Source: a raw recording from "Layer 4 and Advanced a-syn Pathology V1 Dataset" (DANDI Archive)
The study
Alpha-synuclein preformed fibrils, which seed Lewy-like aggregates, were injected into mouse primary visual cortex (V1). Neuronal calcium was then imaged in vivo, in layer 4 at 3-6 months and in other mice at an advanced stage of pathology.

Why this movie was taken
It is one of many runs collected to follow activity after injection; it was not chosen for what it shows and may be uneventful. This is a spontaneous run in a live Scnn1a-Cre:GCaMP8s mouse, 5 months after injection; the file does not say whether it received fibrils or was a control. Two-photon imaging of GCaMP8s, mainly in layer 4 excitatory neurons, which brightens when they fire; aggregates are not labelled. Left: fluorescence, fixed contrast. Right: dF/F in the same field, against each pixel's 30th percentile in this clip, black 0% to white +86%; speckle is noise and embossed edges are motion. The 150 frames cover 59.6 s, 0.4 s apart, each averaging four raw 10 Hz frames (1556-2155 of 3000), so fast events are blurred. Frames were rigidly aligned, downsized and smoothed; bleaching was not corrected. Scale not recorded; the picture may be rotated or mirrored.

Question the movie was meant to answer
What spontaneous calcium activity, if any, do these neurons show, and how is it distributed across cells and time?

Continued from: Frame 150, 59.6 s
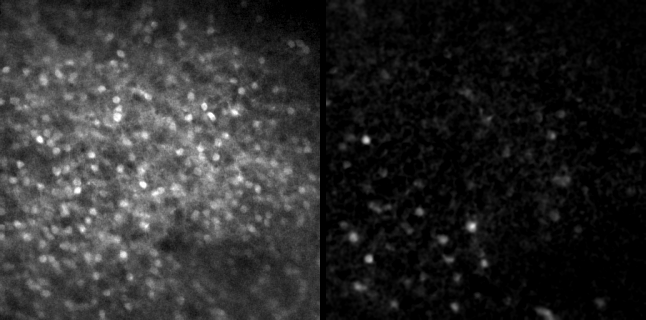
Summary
Layer 4 excitatory neurons in V1 receive thalamic input and excite one another, while unlabelled inhibitory neurons restrain them. Spikes admit calcium, which brightens GCaMP8s until pumps and buffers clear it. Throughout the minute, small, changing sets of neurons were active while most stayed near baseline. About a dozen somata were raised at 0.0 s, and others took over by 5.6 s. Lulls, such as 15.2–16.8 and 25.6–26.8 s, separated these episodes. Three distant neurons became active nearly together around 17.6–18.0 s. The broadest burst came at 30.8 s, with about 25 of some 310 somata raised, most strongly on the right. An upper-middle arc followed at 34.0–43.2 s, and lower-left cells at 47.2–50 s. From about 54 s most of the opening group became active again. The neuropil brightened briefly by about 15–24% at 1.2, 5.6, 13.2, 17.2, 27.2, 30.4–31.2, 36.8, 45.6, 52.0, 54.8 and 59.2 s. Movement often accompanied these glows but does not explain them: almost no soma fell below baseline, glows at 30.4, 31.2 and 52.0 s came with little displacement, and shifts at 6.4 and 43.2 s brought little glow.

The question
The movie answers partly. Spontaneous activity is present and sparse, with local grouping, one broad burst, a recurring group and intervals of relative quiet. Frames at 0.0, 18.0 and 46.4 s show isolated active somata among quiet neighbours; 30.8 and 34.0–40.4 s show grouping. Somata that remain bright after glows collapse, at 6.0, 18.0, 27.6 and 46.4 s, best separate firing from shared brightening. The 30.8 s burst is the best candidate for a population event, but it involves under a tenth of the somata, and whether it exceeds chance depends on how much of the glow is calcium. Spike rates, exact synchrony and the true active fraction remain unresolved because of 0.4 s averaging, possible common brightness changes and a percentile baseline that can hide steady firing. The movie cannot address alpha-synuclein effects without treatment information or comparison animals.

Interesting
1. A group of neurons recurs. Of the 13 somata most active in the opening second, nine are active again at 54.4–55.6 s; up to five also appear around 30–34 s. The match is closer than independent timing of the same cells usually gives. They may share input or be more excitable. Confidence is moderate, from one repeat; detecting ensembles across all 3000 raw frames would test it.

2. The upper-middle arc stayed active for several seconds and declined roughly together. Mutual excitation or shared thalamic input could sustain it. Confidence is moderate for grouping, low for mechanism; shuffled-timing controls, thalamic axon imaging and single-cell stimulation would help.

3. The glows may be brief shared drive to layer 4 dendrites and axons. Regional peaks at 30.4–31.2 and 52.0 s favour this, whereas the near-uniform glows could be common brightness changes. In other work, an activity-independent label changed by only about 1% at running onset in layer 2/3 (PMC12119086), far less than here. Confidence is low to moderate; running and pupil recordings with an activity-independent second fluorophore would decide it.

